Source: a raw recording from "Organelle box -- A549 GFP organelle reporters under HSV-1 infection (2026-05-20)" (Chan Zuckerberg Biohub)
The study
Live human lung adenocarcinoma A549 cells, each well carrying one GFP-tagged organelle marker, are left uninfected or given mCherry-tagged herpes simplex virus 1 (HSV-1) at MOI 3 and imaged on a spinning-disk confocal.

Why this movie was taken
It is one of 16 fields of infected well C3, in a collection made to record organelle reporters with and without virus; 9 fields of well D3 are the uninfected control for this marker. Top left: GFP-tagged COG8, a Golgi apparatus marker (maximum projection, which may not span the cells' whole depth). Top right: label-free phase reconstructed from brightfield, one plane. Bottom left: the virus's mCherry, which fills infected cells, one plane. Bottom right: Hoechst (DNA), one plane. There are 8 frames, at 0, 3, 6, 9, 12, 15, 18 and 21 h after virus addition; 0.349 µm per pixel. Cells can move, divide or detach unseen between frames. Fluorescence is shown at fixed contrast with gamma 0.7, and the brightest parts can saturate. Bleaching, drift and focus are not corrected. Fields of one well may overlap and are not independent replicates. The field was not chosen for what it shows and may be uneventful.

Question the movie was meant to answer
Do the COG8 marker, cell shape, viral mCherry and DNA stain change over 21 h after virus addition and, if so, when and in which cells?

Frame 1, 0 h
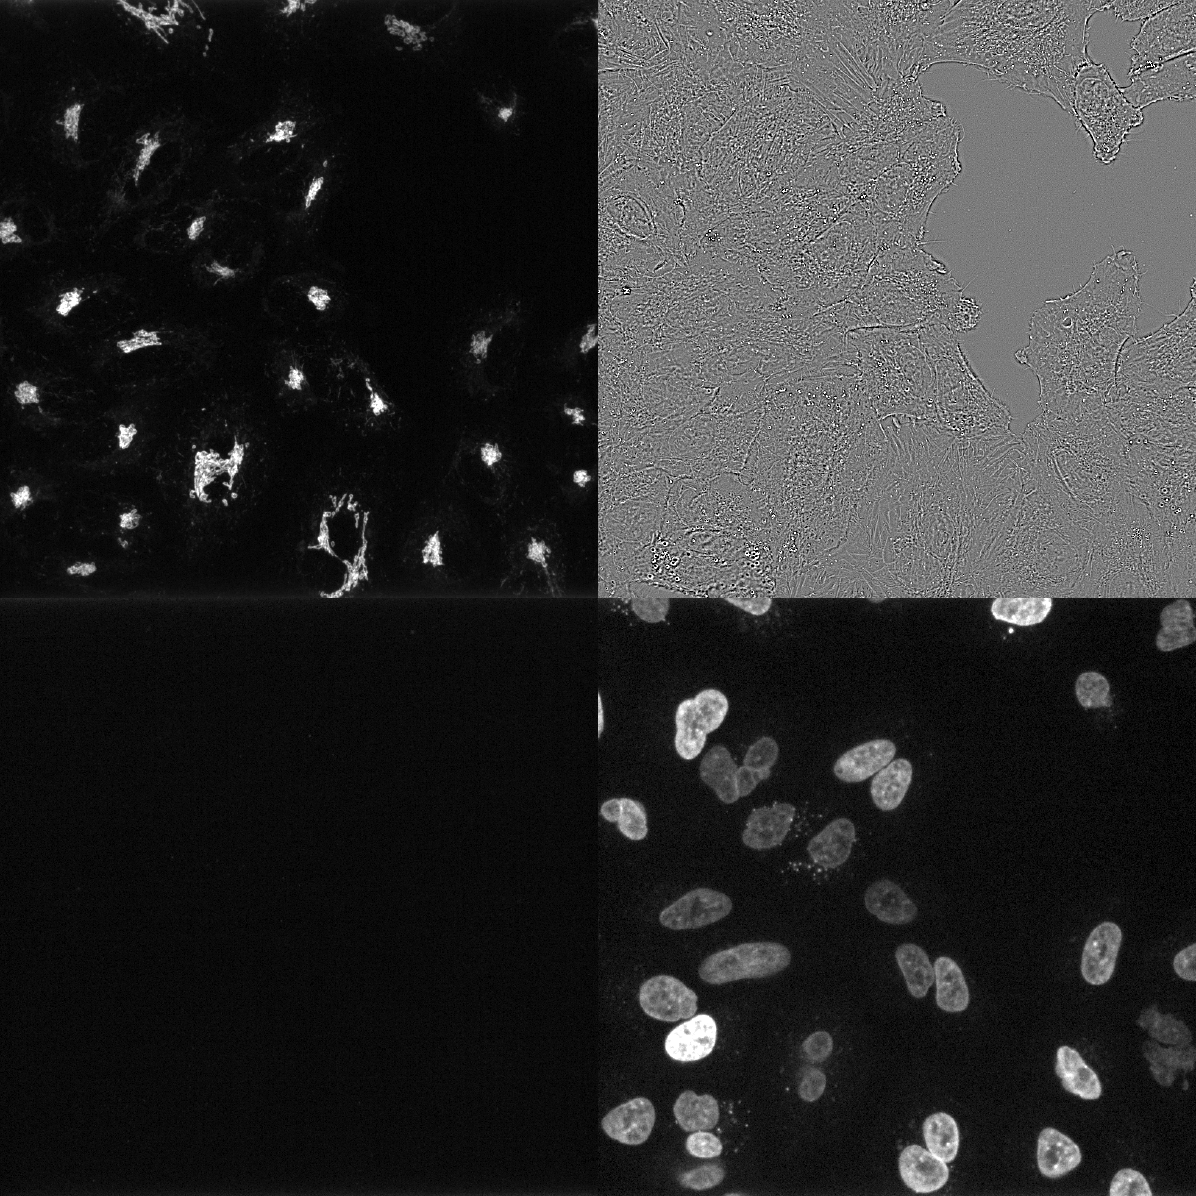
These A549 cells are an epithelial sheet about to meet a virus that needs both their nuclei and their secretory pathway. COG8 belongs to the COG complex, which tethers vesicles recycling Golgi enzymes between cisternae, so its GFP tag reports where Golgi membranes sit. Microtubules and dynein normally gather these stacks into a ribbon beside the nucleus. In other work, HSV-1 capsids deliver DNA into the nucleus, where it is transcribed and replicated; viral glycoproteins then pass through the Golgi, and new particles are enveloped on trans-Golgi or endosomal membranes. The experiment asks whether that takeover reorganizes the Golgi, nuclei and cell shape.

At 0 h the cells show no sign of viral gene expression: mCherry is at background, though this cannot exclude virus already bound or entering. Most cells hold COG8 in one compact juxtanuclear cluster, while a few have an extended Golgi, including one wrapped around a nucleus and another around a pair of small, dim nuclei. The cells are flat and spread, with a cell-free gap in the sheet. Most nuclei are smooth interphase ovals, but some are lobed or irregular, and DNA-positive specks lie near a few. This variation precedes visible infection, so later changes must be judged cell by cell.

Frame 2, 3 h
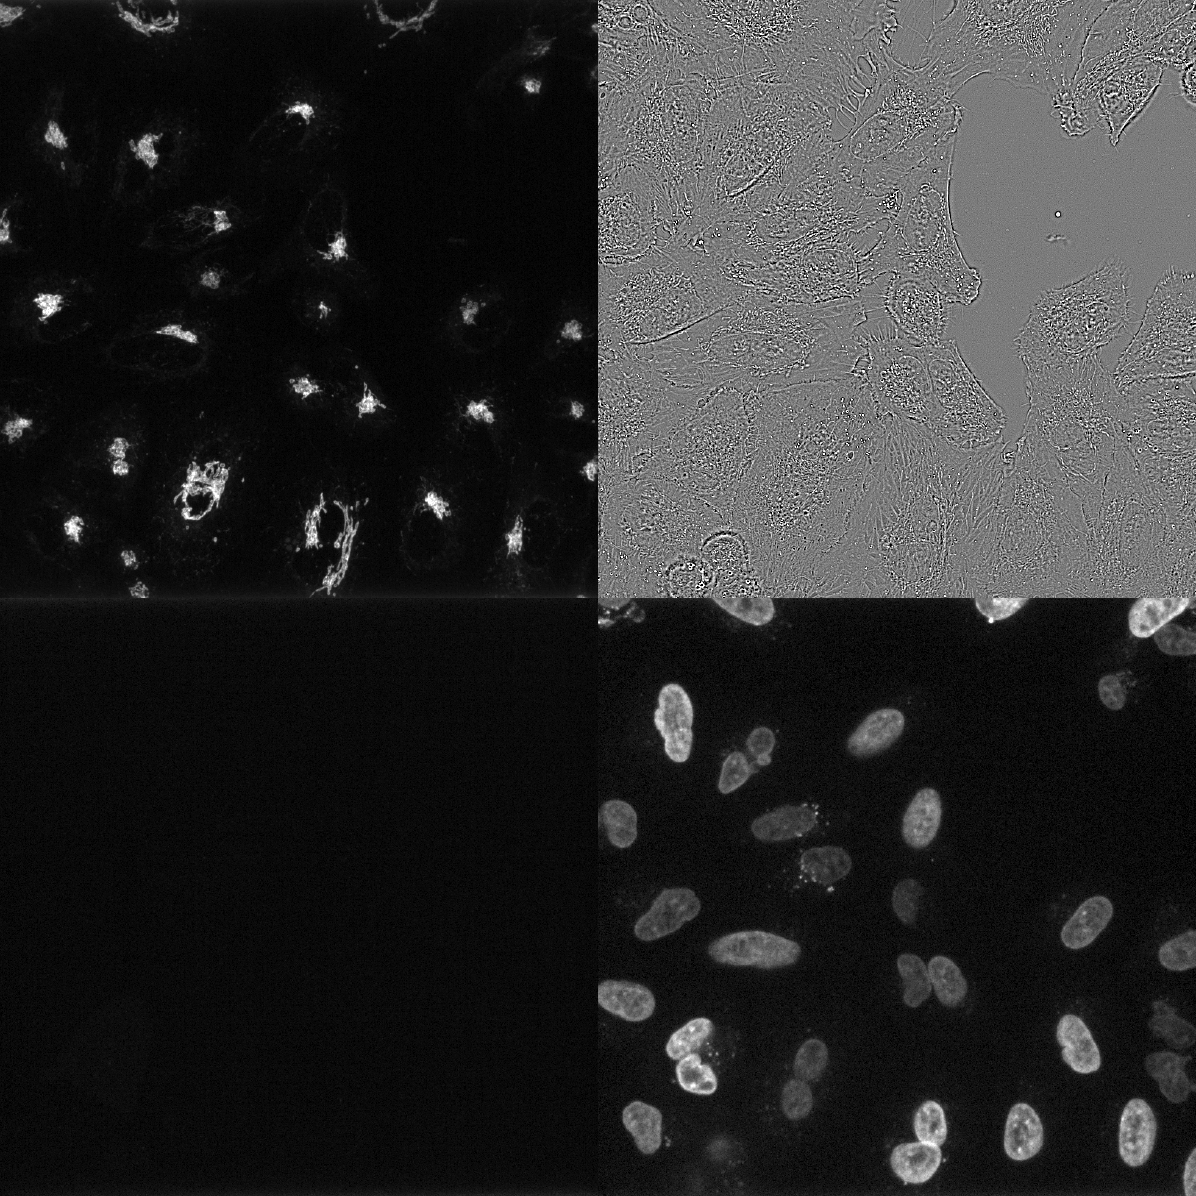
At 3 h most cells still behave as a motile, spread epithelium, but the virus has probably begun expressing in one of them. Viral mCherry is at background everywhere except a very faint rise that fills a single lower-left cell, the one holding two bright nuclei, and stops at its border with the large neighbour. Onset of an HSV-1 fluorescent reporter can differ by more than 3 h between cells in one dish [PMC5671993], so a dark cell may already be infected.

COG8 remains mostly in compact juxtanuclear clusters, and the two extended Golgi networks persist, so the COG-marked Golgi has not dispersed. Two previously touching nuclei beside the gap have separated, each with its own Golgi, as their cells migrate and the gap's edge reshapes. The brightest nucleus seems replaced by two smaller ones beside paired COG8 clusters, probably an unseen division; this is the faintly mCherry-positive cell, and one of the pair has dark patches. At the lower-left border, two cells have rounded up while nearby DNA signal blurs, compatible with mitosis, loosening or early damage; without mCherry there, infection cannot be blamed.

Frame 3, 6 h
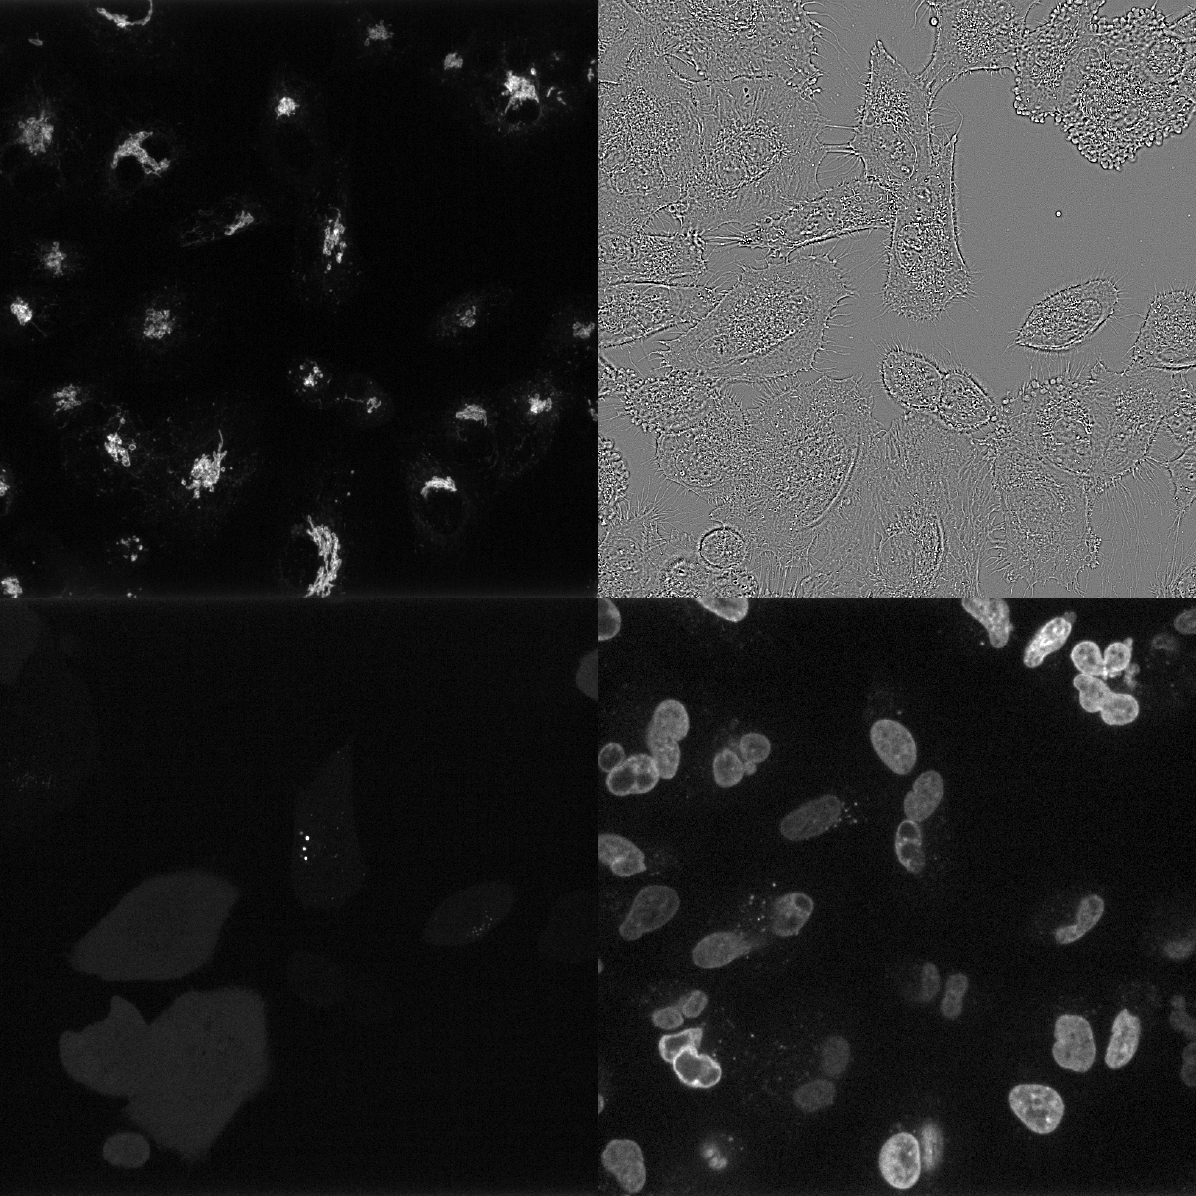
The virus is now expressing its genes, unevenly. mCherry fills a lower-left group, including the elongated cell above it and the rounded cell below, while cells beside the gap are fainter and many remain dark. The faint 3 h cell was therefore early expression. Its mCherry is now level with that of its large neighbour, dark at 3 h; one outline encloses both nuclear pairs and both Golgi clusters, and no step or border divides them. The two have probably fused and shared cytoplasm, though independent infection to equal levels is possible.

Several nuclei in mCherry-positive cells have opened large Hoechst-poor areas, with DNA stain pushed to the rim, most strikingly in the bright lower-left pair. In other work, HSV-1 replication compartments grow this way and displace host chromatin; enlarged nucleoli are an alternative.

Infected and dark cells alike have retracted, leaving fine fibres and wider gaps, and a dark upper-right group with clustered nuclei is blebbing. Uninfected sheets instead keep closing their gaps, so retraction goes with virus exposure even where mCherry is absent. COG8 has loosened into pieces in the gap-edge cell and scattered into specks in the rounded one, where mitosis could also do this, but most Golgi clusters remain juxtanuclear. Visible nuclear remodelling thus precedes general Golgi dispersal.

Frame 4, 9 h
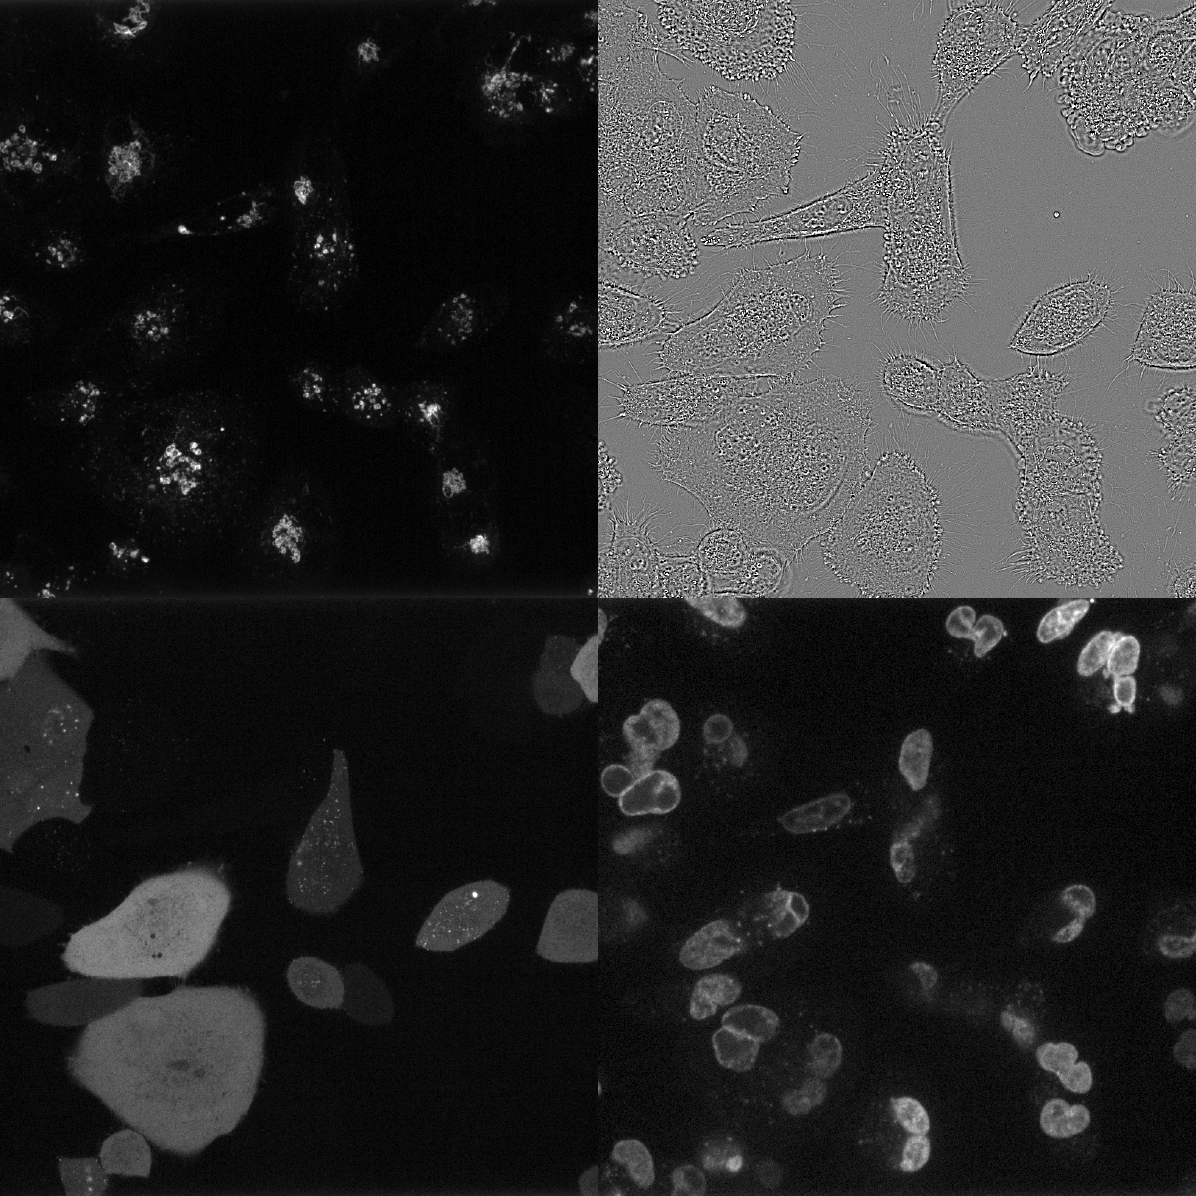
Viral gene expression has accelerated and reached more cells, and the Golgi is now giving way. mCherry has risen steeply in the early lower-left group and moderately in the gap-edge cell, the isolated oval cell and several border cells, although others stay dark. This staggered onset probably reflects differences in virus dose and cell state. Small mCherry puncta have also appeared in a few cells whose cytoplasm is still almost dark, such as two at the left; these could be viral protein in vesicles or material taken up from outside.

In most mCherry-positive cells, COG8 has broken into rounded, ring-like clumps that stay near the nucleus, so the ribbon is fragmenting without full dispersal. Heavy glycoprotein and membrane traffic or microtubule changes could drive this. Some dark cells have also lost extended Golgi, while lower-right dark cells keep compact clusters; mCherry may lag infection, or stress may contribute. More nuclei show rim-confined DNA, consistent with expanding replication compartments.

In the large lower-left cell, the two nuclear pairs have moved toward each other, from about 25 to 16 µm mean distance from their common centre, and the two Golgi clusters have become one. This gathering within one smooth outline strengthens the case for a syncytium. Retraction continues in positive and dark cells. The rounded cell's six-hour persistence makes ordinary mitosis less likely.

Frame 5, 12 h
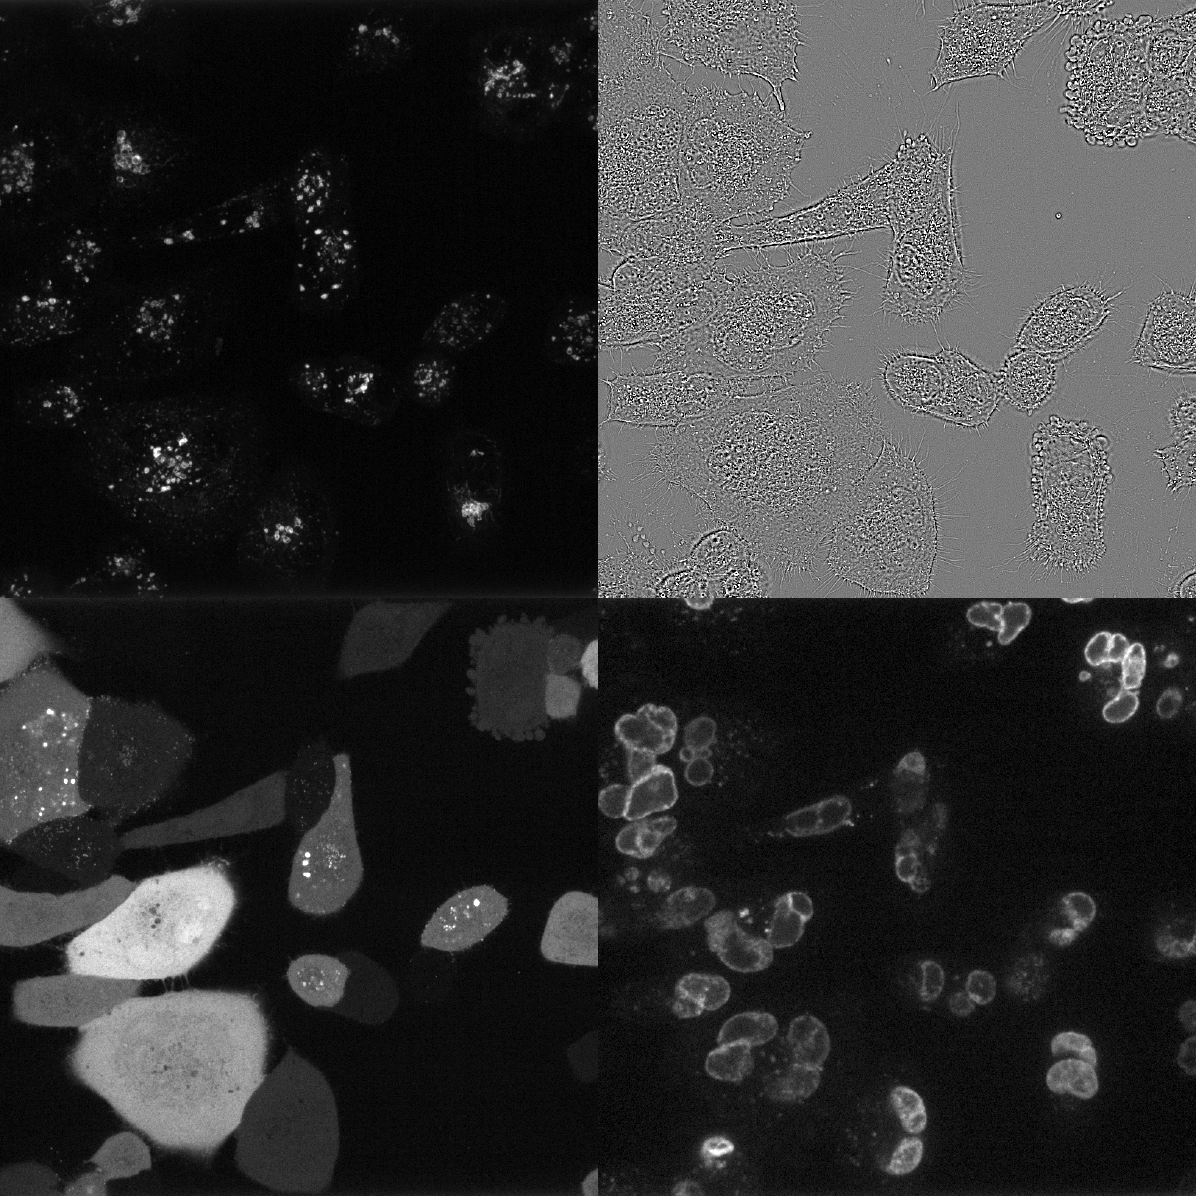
Viral gene expression has spread to most of the field by 12 h. The elongated process cell, the top border cell, the blebbing upper-right cell and the neighbour of the large lower-left cell now show dim mCherry, while the elongated early cell and the large one have both more than doubled since 9 h. Two left-hand cells that held only puncta at 9 h now show diffuse mCherry too. Sharp mCherry steps between touching cells argue against general fusion, but the large cell's nuclei have drawn a little closer within one outline, consistent with a syncytium there.

COG8's ring-like clumps have broken into smaller, separate bodies, strewn widely in the gap-edge cell, so Golgi fragmentation is progressing. DNA is rim-confined in more nuclei, including the upper-right cluster. The lower-left rounded cell has a small, bright nucleus with DNA stain around two cleared holes, which looks more like an infected nucleus than a mitotic plate or a dying clump.

Bright mCherry puncta have enlarged in moderately positive cells; lysosomal accumulation or viral protein aggregates could explain them. The lower-right mCherry-dark cells have contracted, with blebbed edges and clustered nuclei, so undetected infection or general stress remains possible.

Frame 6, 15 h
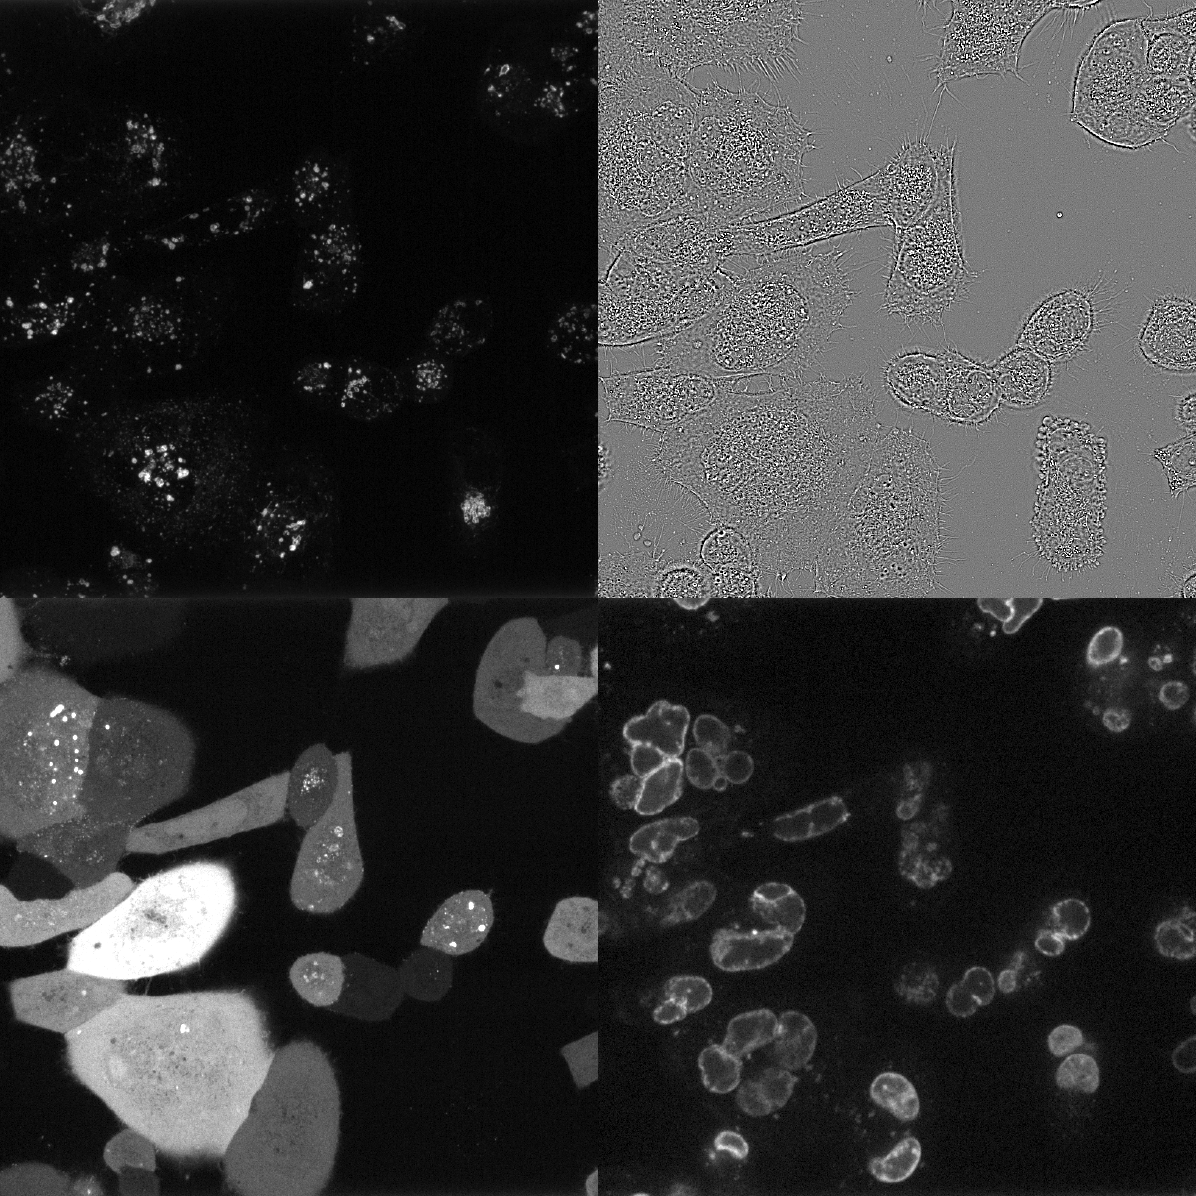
Late-starting cells are now catching up in viral expression while the Golgi keeps breaking down. mCherry has risen about threefold in the process cell, the top border cell and the large cell's neighbour, and appears dimly in the middle of the small chain. The elongated early cell now saturates, and the large one has slowed to a rise of about a fifth. mCherry steps between touching cells stay sharp, again arguing against general fusion, while the large cell's four nuclei stay grouped.

In the gap-edge cells, COG8 has become finer specks; the large cell keeps coarse juxtanuclear bodies amid scattered ones. The blebbed lower-right cells, still without diffuse mCherry though a few faint puncta have appeared, instead have one compact COG8 cluster and evenly stained nuclei, so fragmentation tracks infection better than general stress does. Cleared, rim-lined nuclei in the early cells have swollen, consistent with growing replication compartments.

The upper-right cell has lost its blebs and rounded smoothly against its neighbours, so that blebbing was not terminal. The lower-left rounded cell's nucleus is now kidney-shaped with a cleared interior and bright rim, and its mCherry is steady, as in other infected cells.

